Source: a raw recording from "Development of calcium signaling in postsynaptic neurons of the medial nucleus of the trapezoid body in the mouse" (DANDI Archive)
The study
The MNTB is an auditory brainstem relay of glycinergic neurons, each driven by a giant glutamatergic synapse, the calyx of Held. The collection images calcium in slices from mice aged one day to three weeks, spanning hearing onset (about day 12), during receptor agonists or electrical stimulus trains, to ask how receptor-driven calcium signalling changes with age.

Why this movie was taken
One of many recordings; here DHPG, an agonist of group I metabotropic glutamate receptors, is applied to a postnatal day 7 slice in a run also testing the blockers MPEP (an mGluR5 antagonist) and "JNJ" (exact compound not given). Times, order and doses are not stored. Widefield GCaMP fluorescence brightens as calcium rises. Left: fluorescence, uncorrected for bleaching. Right: dF/F against the first 40 s, roughly bleaching-corrected; dark grey no change, black -6.4%, white +19.1%. 96 frames, 0 to 1427 s, about 15 s apart (one in 5 raw frames), so brief events can be missed. Pixels binned 4x4; no motion correction; scale unknown. Paired light and dark edges can mean movement or focus change; slowly darkening cells, bleaching; bands or uniform shifts, optics.

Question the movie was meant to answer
Does calcium in MNTB neurons at this age change during a run with DHPG and the blockers, and if so when and in which cells?

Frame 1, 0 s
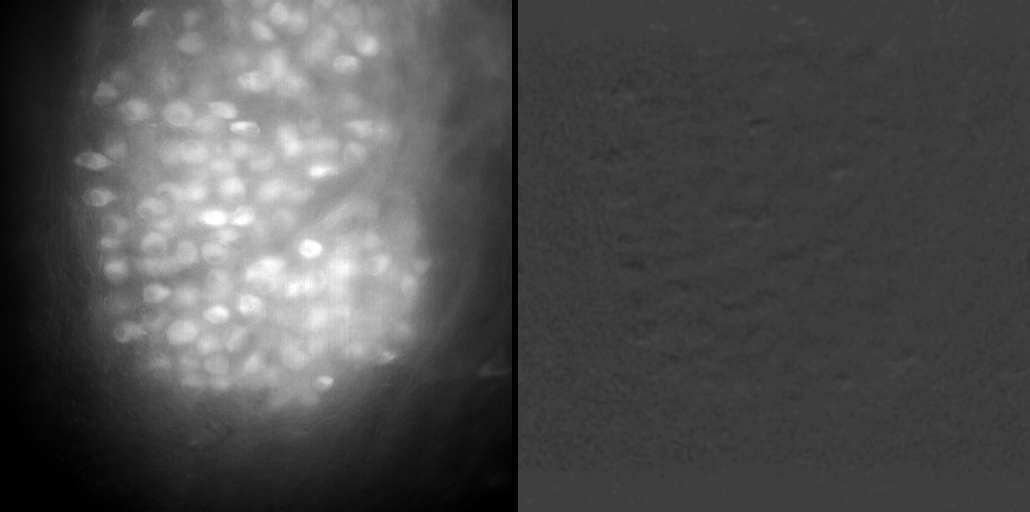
The MNTB neurons here are resting, five days or so before hearing begins. Dozens of rounded somata pack the nucleus, which ends along a clear border with darker, weakly labelled surrounding tissue. In other work, each principal neuron at this age is already contacted mainly by one calyx of Held, whose glutamate opens AMPA and NMDA receptors and can also reach metabotropic receptors. The glycinergic neuron then relays inhibition to other auditory brainstem nuclei. Slicing cuts off the cochlea, so the patterned bursts that drive this pathway before hearing are absent.

DHPG bypasses the synapse and activates mGluR1 and mGluR5. These normally couple through Gq and phospholipase C to IP3, which releases calcium from the endoplasmic reticulum, often followed by entry across the plasma membrane. MPEP should remove the mGluR5 share; JNJ is possibly an mGluR1 blocker, but its identity is not given.

Several somata show a bright rim around a dimmer centre, fitting GCaMP kept out of the nucleus, while a few are bright throughout. That could reflect more indicator, higher resting calcium or better focus, so brightness alone does not rank their calcium. The dF/F map is nearly flat, with no cell-shaped rise, as expected inside its own reference period.

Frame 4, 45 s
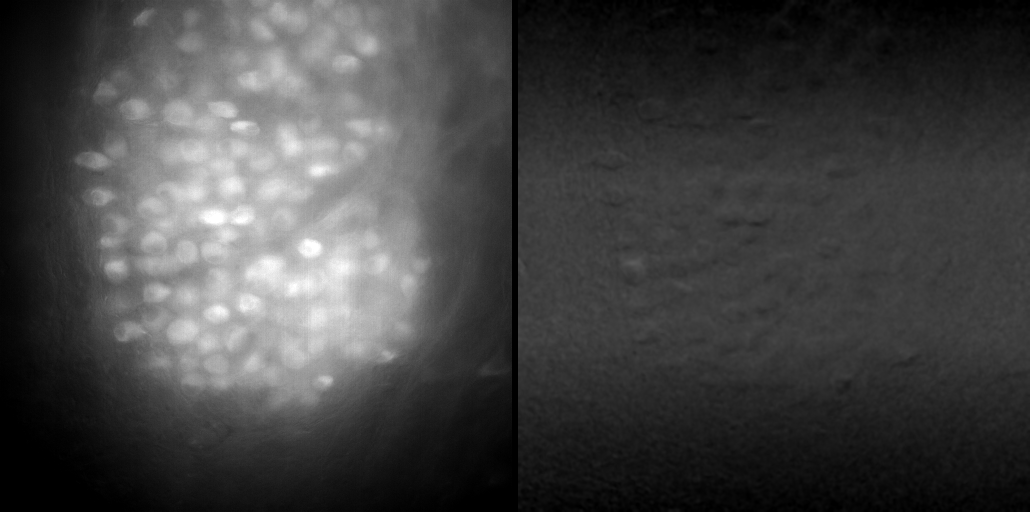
The MNTB population is still at rest, with no shared calcium rise that would suggest DHPG has reached the cells and engaged their receptors. The exception may be one neuron at the edge of the nucleus: its soma was slightly below baseline at 0 s, is faintly above it by 30 s and clearer at 45 s, by only a few percent. If real, this is a slow, single-cell rise, probably spontaneous: a little calcium entry during depolarisation, or release from its own stores. A bath-applied agonist would be expected to recruit many neurons, though not necessarily at once.

The evidence is weak, because this soma also has a darker lower edge and many neighbours show thin paired edges, so a small tissue shift could contribute. The broad dark bands cross nucleus and surrounding tissue alike, so they are optical and not a fall in neuronal calcium.

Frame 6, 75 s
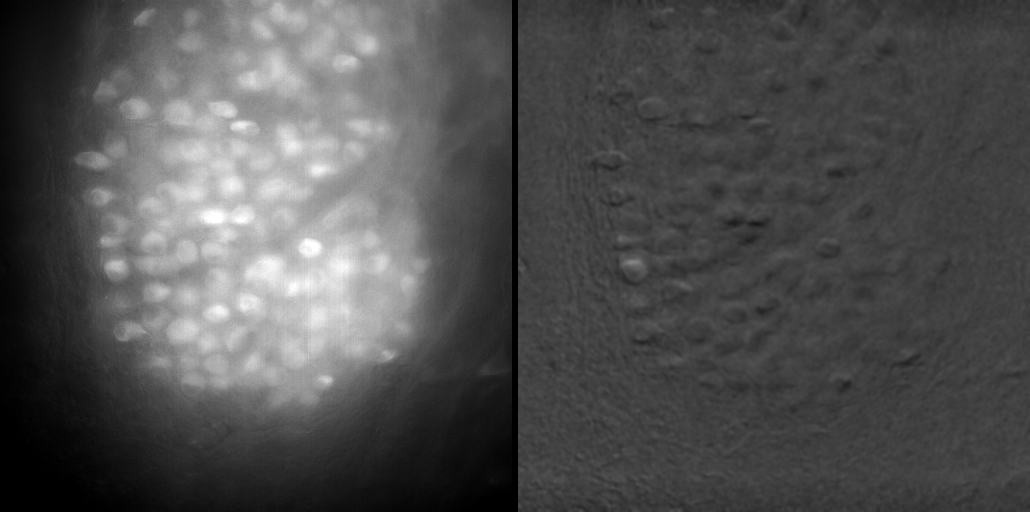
The single neuron at the edge of the nucleus is still gaining calcium, while the MNTB population stays at rest. Its signal strengthens from 45 to 60 to 75 s and now fills most of the soma, still only several percent above baseline. This strengthens the earlier tentative reading of a real, slow rise. A climb over tens of seconds does not look like one brief synaptic event. It is more likely a sustained small depolarisation letting calcium in, slow store release, or weakening calcium extrusion in a stressed cell, though a gradual focus change could add to it.

The other somata develop stronger light-and-dark edges or thin rims without filling in, so the tissue is probably drifting slightly rather than the cells responding together. Nothing yet suggests that DHPG has engaged group I receptors across the nucleus. The broad bands vanish at 75 s in nucleus and surroundings alike, confirming they were not neuronal.

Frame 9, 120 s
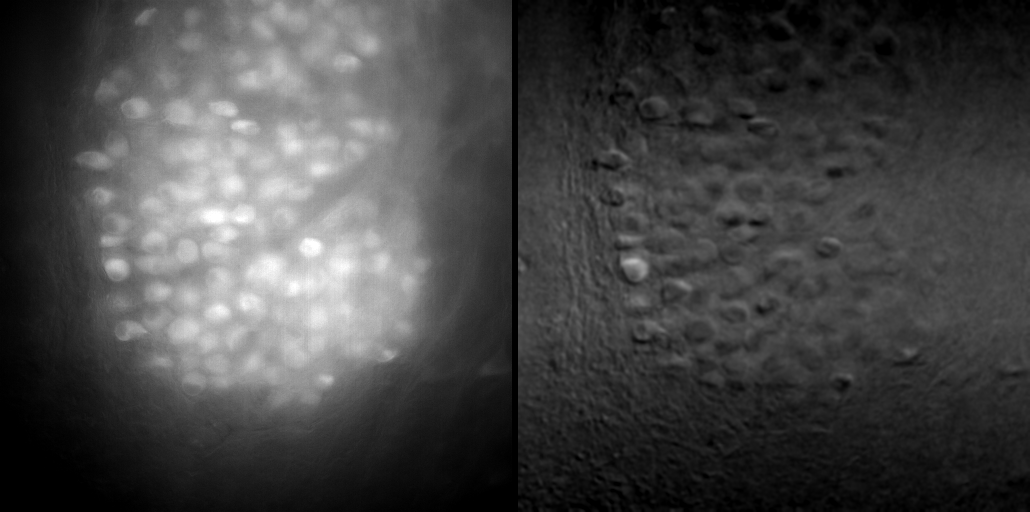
The lone neuron at the nucleus edge keeps accumulating calcium, while the MNTB population as a whole still shows no response. Its soma brightens from 75 through 105 s to about 7% above baseline, then changes little by 120 s. The rise has now lasted more than a minute without an obvious fall, so calcium entry or store release is probably outpacing extrusion by the plasma membrane and ER pumps. A persistent leak in a cell damaged by slicing would fit as well as spontaneous activity. Its lit side has a brighter edge, so drift probably inflates the peak there.

A second neuron, in mid-nucleus beside a pair of very bright somata, also changes: its whole soma gains 2-3% against its surroundings between 75 and 105 s and holds that to 120 s. This is probably spontaneous firing or a small store release in one cell. Other somata mostly sharpen into rims and paired light and dark edges, including fibre-like texture outside the nucleus, which points to growing tissue displacement and not to recruitment by DHPG.

The darkening toward both ends of the field at 120 s spans neurons and surroundings alike, so it is illumination and not calcium loss. Group I receptor activation remains unsupported, whether or not drug has arrived.

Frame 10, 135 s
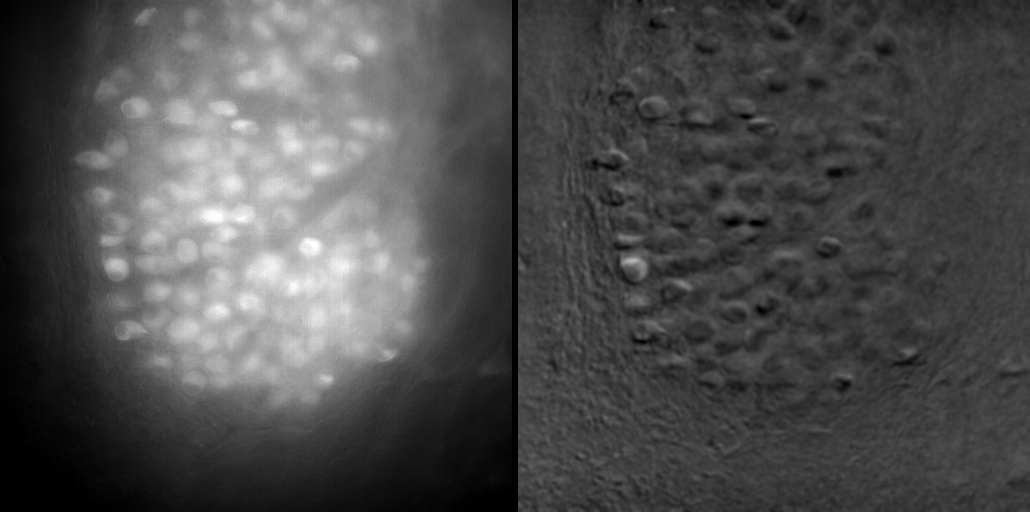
The MNTB neurons did not visibly change their calcium over these 15 s. The lone neuron at the nucleus edge holds its elevated level, neither climbing further nor recovering. Entry or release and extrusion may therefore have come into balance at a higher set point, which fits a sustained depolarisation or a leak better than a discrete release event. However, a stable focus offset would also look like a plateau.

No other soma fills in. The same neurons keep the same light upper and dark lower edges as at 120 s, so the tissue has stayed displaced without a new group of cells being recruited. Many somata in the nucleus now look slightly darker than the surrounding tissue. This is probably the returning even illumination plus defocus or uneven bleaching, and is too small to call a calcium fall. At more than two minutes, the population still gives no sign of group I receptor signalling.

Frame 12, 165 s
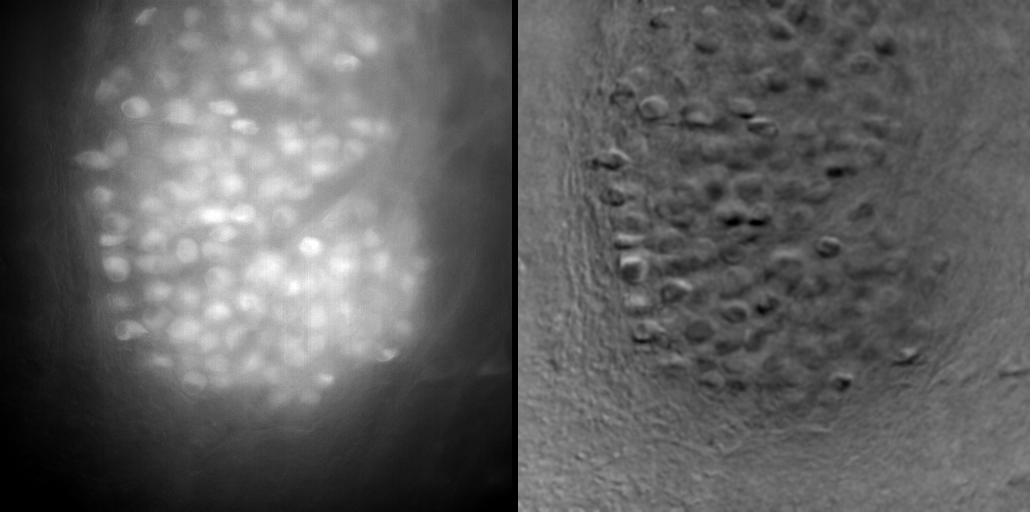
The lone neuron at the nucleus edge is losing its raised signal. Its soma still glows at 135 s, has dimmed by 150 s and is back to about its starting level against its surroundings by 165 s, with a brighter upper margin left in the dF/F map. Neighbours keep the same paired edges throughout, so drift does not explain the loss. The rise took over a minute and the fall about 30 s. Either the drive for entry or store release has stopped, letting plasma membrane pumps, Na+/Ca2+ exchange and ER uptake clear the calcium, or a failing membrane is beginning to let GCaMP itself escape. Fluorescence alone does not yet separate these.

The mid-nucleus neuron that brightened by 105 s falls by 1-2% at 165 s, so its calcium appears to go up and down. No group of somata fills in, and group I receptor recruitment remains unsupported.

From 150 s the field also gains a smooth glow without cell shapes, roughly as large in the surrounding tissue as in most of the nucleus, so it gives a bigger fractional change where labelling is dim. Calcium reported by GCaMP should scale with the indicator, so this is probably added background light. Three other DHPG-plus-blocker runs of this collection show a similar rise at a similar time. It may therefore mark a solution change, possibly agonist arrival, but that is a guess.

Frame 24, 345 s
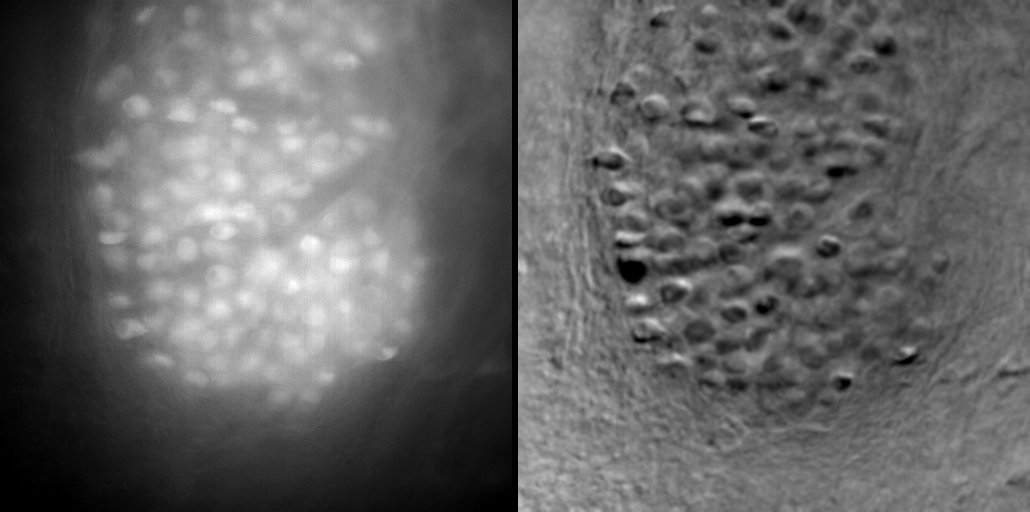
The lone neuron at the nucleus edge has probably died and lost most of its GCaMP. Its soma falls below baseline by 180 s, reaches the floor of the dF/F scale across its whole profile by 225 s, and stays there through 345 s. In raw fluorescence a bright cell at 165 s is reduced to a faint disc by 240 s while its neighbours remain. Pumping calcium out could dim GCaMP, but a loss this deep without recovery fits membrane failure and leakage of cytosolic indicator better; a sudden focus shift of this one cell is less likely. The earlier slow rise then looks like calcium overload in a failing neuron. In slices from mice of nearly this age, trauma leaves neurons with persistent calcium load alongside dying cells (PMC11232372), so slice damage is plausible, though excitotoxicity cannot be excluded. The rise began well before the field-wide glow that appeared from 150 s, so if that glow marks agonist arrival, the agonist did not start it.

The mid-nucleus neuron keeps fluctuating: it brightens at 195 s, dims at 240 s and rises by about 3% at 270 s, filling its soma each time. These reversals in one cell, with its neighbours unchanged, are probably spontaneous calcium activity sampled too sparsely to resolve.

The other MNTB neurons show no shared calcium rise. Their paired edges strengthen in place and the somata blur, indicating continuing drift and defocus. One dying cell and one active cell are not evidence of group I receptor signalling.

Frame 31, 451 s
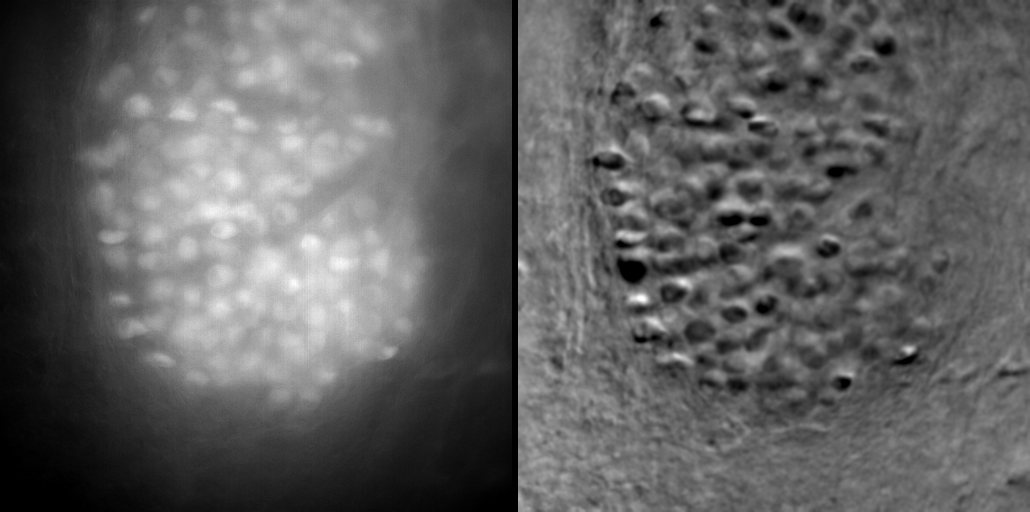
The MNTB population stays quiet from 345 to 451 s, with no shared calcium rise. The neuron at the nucleus edge remains at the floor of the dF/F scale for the whole interval and its raw signal is steady. With more than three minutes and no return, loss of its cytosolic GCaMP through a failed membrane still fits better than a living cell holding its calcium low.

The active mid-nucleus neuron brightens again by about 2% at 376 s, stays high to 436 s and dims by 451 s. One cell changing alone fits spontaneous activity better than a bath-applied agonist, which should recruit many.

The soma just beyond the lost neuron goes on brightening to the top of the dF/F scale by about 421 s, after which further change there is hidden. In raw fluorescence it is sharpening from a blur into a defined outline, so it is coming into focus and need not be gaining calcium. The slice is still moving slowly, and the other neurons keep dark centres and light margins. Either DHPG has not reached the cells, or group I receptors are blocked or too weakly coupled to calcium to show here; the movie cannot separate these.

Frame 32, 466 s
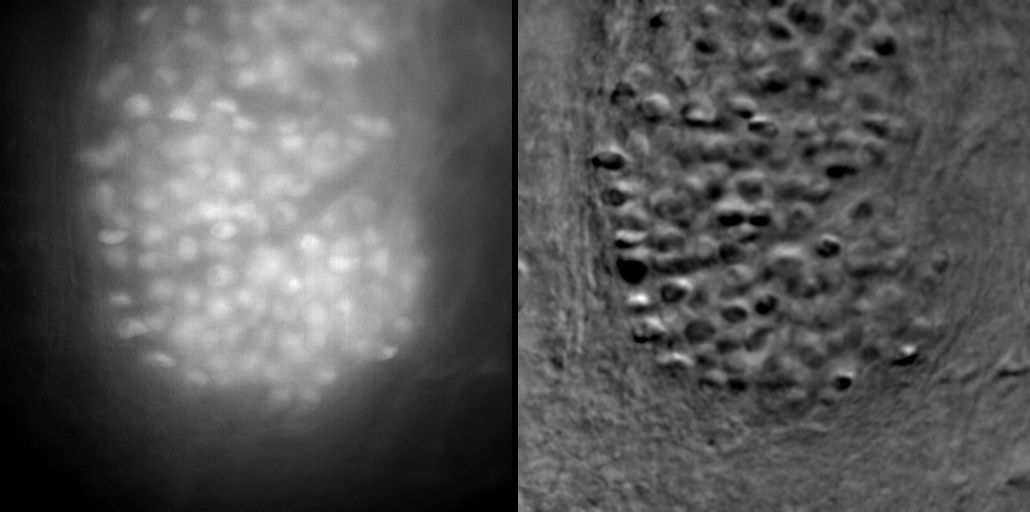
The MNTB neurons did not visibly change their calcium between 451 and 466 s. The same somata keep the same dark centres and light margins, and no further cell fills in, so nothing here suggests mGluR1 or mGluR5 releasing stored calcium across the nucleus. The neuron at the nucleus edge stays at the floor of the scale with an unchanged outline, consistent with lost indicator. The soma just beyond it keeps its bright margin without spreading, which adds nothing to the case for calcium gain in that neighbour.

The weakly labelled tissue around the nucleus darkens smoothly by about 2%, without cell or fibre shapes, and the nucleus dims by about 1%. The background glow that has been raised since about 150 s is beginning to fall. Such a loss weighs most where labelling is dim, and is not calcium falling in axons or glia. It may follow a solution change, as its onset may have done. A brief transient between these samples could still have been missed.

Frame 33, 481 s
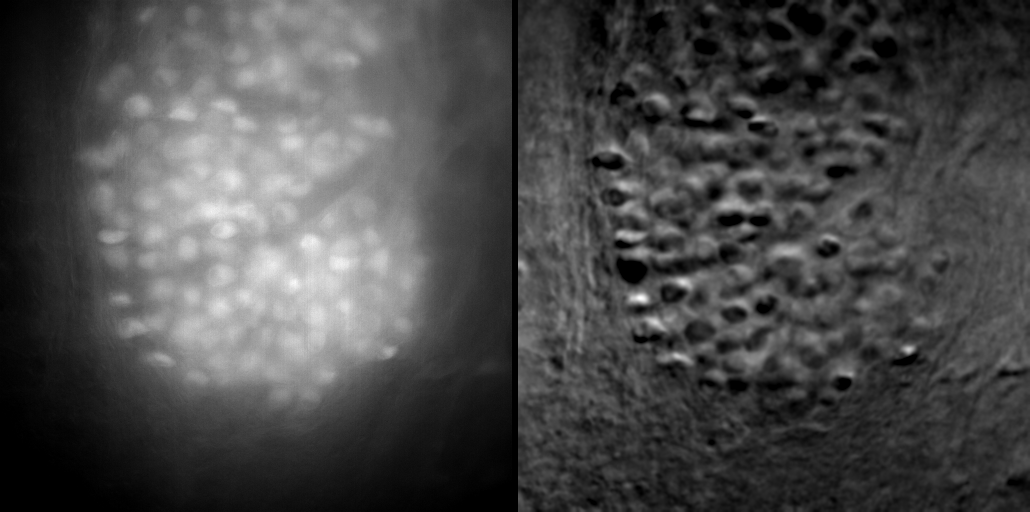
The MNTB neurons did not visibly change their calcium between 466 and 481 s. Relative to their immediate surroundings, the same somata keep the same dark centres and light margins, and none fills in, so there is still no sign of group I receptors releasing stored calcium across the nucleus. The presumed dead neuron at the nucleus edge stays at the floor of the scale, and the soma just beyond it keeps its bright margin without spreading.

Both ends of the field darken, making somata there look as if they lost calcium. The weakly labelled tissue around them falls equally while mid-nucleus neurons hold steady, so this is uneven illumination, as at 120 s, and not a drop in resting calcium or an inhibitory drug effect. A small real response in neurons at those ends could be masked for now; those in the middle remain readable, and they are quiet.

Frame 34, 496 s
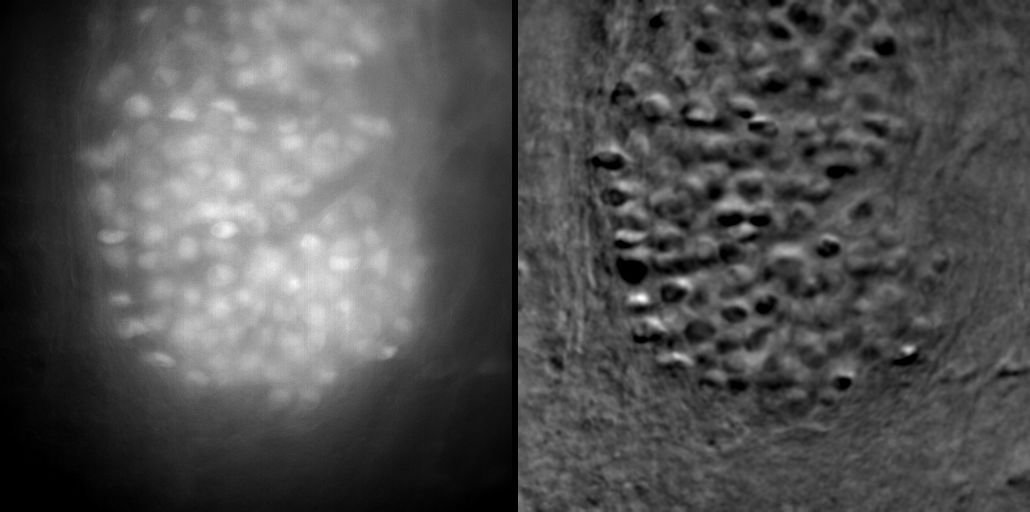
One MNTB neuron, the intermittently active soma in mid-nucleus, brightens again between 481 and 496 s, by about 3% against its surroundings. Its whole soma fills while its neighbours do not change, so this is probably another spontaneous calcium rise in that cell, from firing or store release, and not a response of the population.

Somata at both ends of the nucleus recover from the dip at 481 s together with the weakly labelled tissue around them, so that part is even illumination returning and not calcium entry. The surroundings do not return to their 451 s level, however. The background glow present since about 150 s is now mostly gone, by a similar amount in bright neurons and dim tissue, which does not fit falling calcium in labelled cells.

The presumed dead neuron at the nucleus edge stays at the floor of the scale, and its neighbour's bright margin has not spread. At just over eight minutes, a shared group I receptor response is still not visible at this sampling, whether because DHPG is absent, blocked or only weakly coupled to calcium.

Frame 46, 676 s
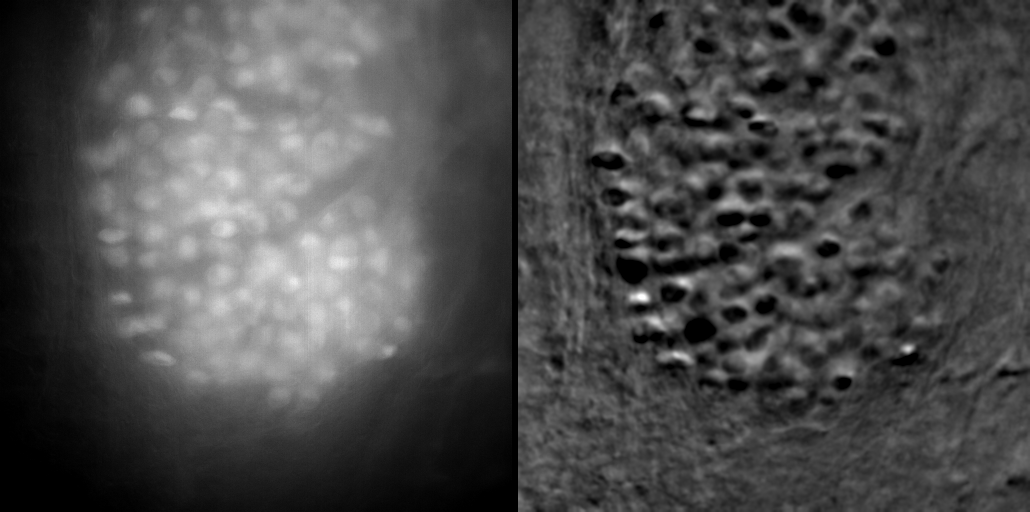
A second MNTB neuron, a few cell diameters inside the nucleus from the first, has probably lost its membrane integrity and its GCaMP. Against its surroundings its soma was steady until 496 s, was falling by 511 s, reached the floor of the dF/F scale across its whole profile by 526 s, and has stayed there through 676 s. Other somata are also reaching that floor, but they fade gradually over minutes with defocus; this one lost about 5% in 45 s, several times faster than any other except the first neuron. Loss that is abrupt, confined to one cell and unrecovered for 150 s fits leakage of cytosolic indicator better than calcium extrusion, bleaching or drift.

Unlike the first neuron, this one showed no calcium rise beforehand, so overload is less supported here, though a brief surge could fall between samples. Slice damage is the likeliest cause; drug toxicity cannot be excluded.

The active mid-nucleus neuron falls back by about 3% from its 496 s peak by 555 s, then changes little, so its bouts have paused or become too brief to sample. The remaining neurons stay quiet, with no shared rise indicating group I receptor signalling.

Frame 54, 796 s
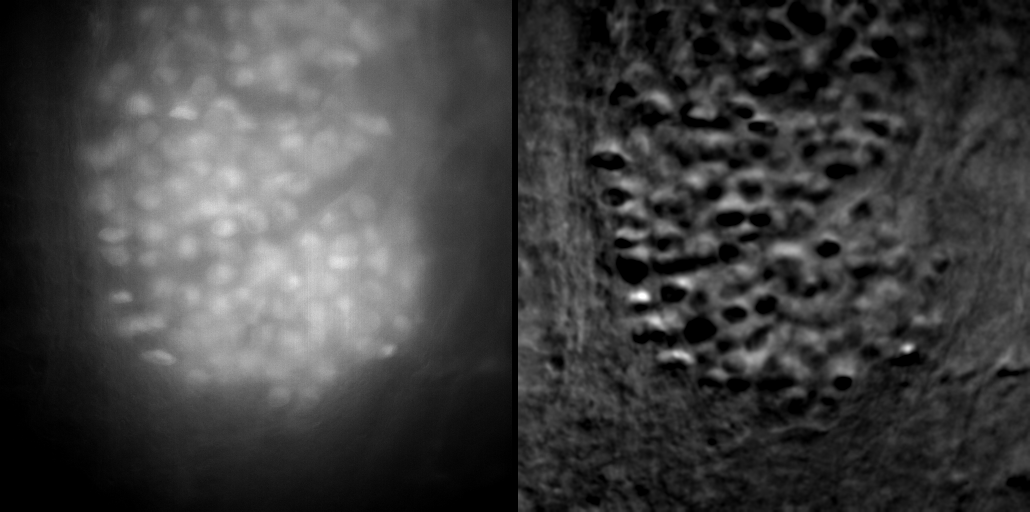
[796 s] The MNTB neurons show no visible change in calcium from 676 to 796 s. Their dark centres and light margins stay fixed from sample to sample, and no soma fills in, so there is still no sign of group I receptors driving a sustained release of stored calcium across the nucleus. Because that coupling can produce brief or oscillating signals, short events between samples remain possible.

The two neurons presumed dead stay at the floor of the dF/F scale, the second now for about 270 s, which further supports lost indicator over a temporary calcium fall. No further neuron shows a similar abrupt loss, so the damage is not visibly spreading through the population, as might be expected of a generally toxic drug effect.

The darkening at both ends of the field at 796 s includes the weakly labelled surroundings, so it is uneven illumination again. It could mask small responses there, but mid-nucleus neurons remain readable and quiet.

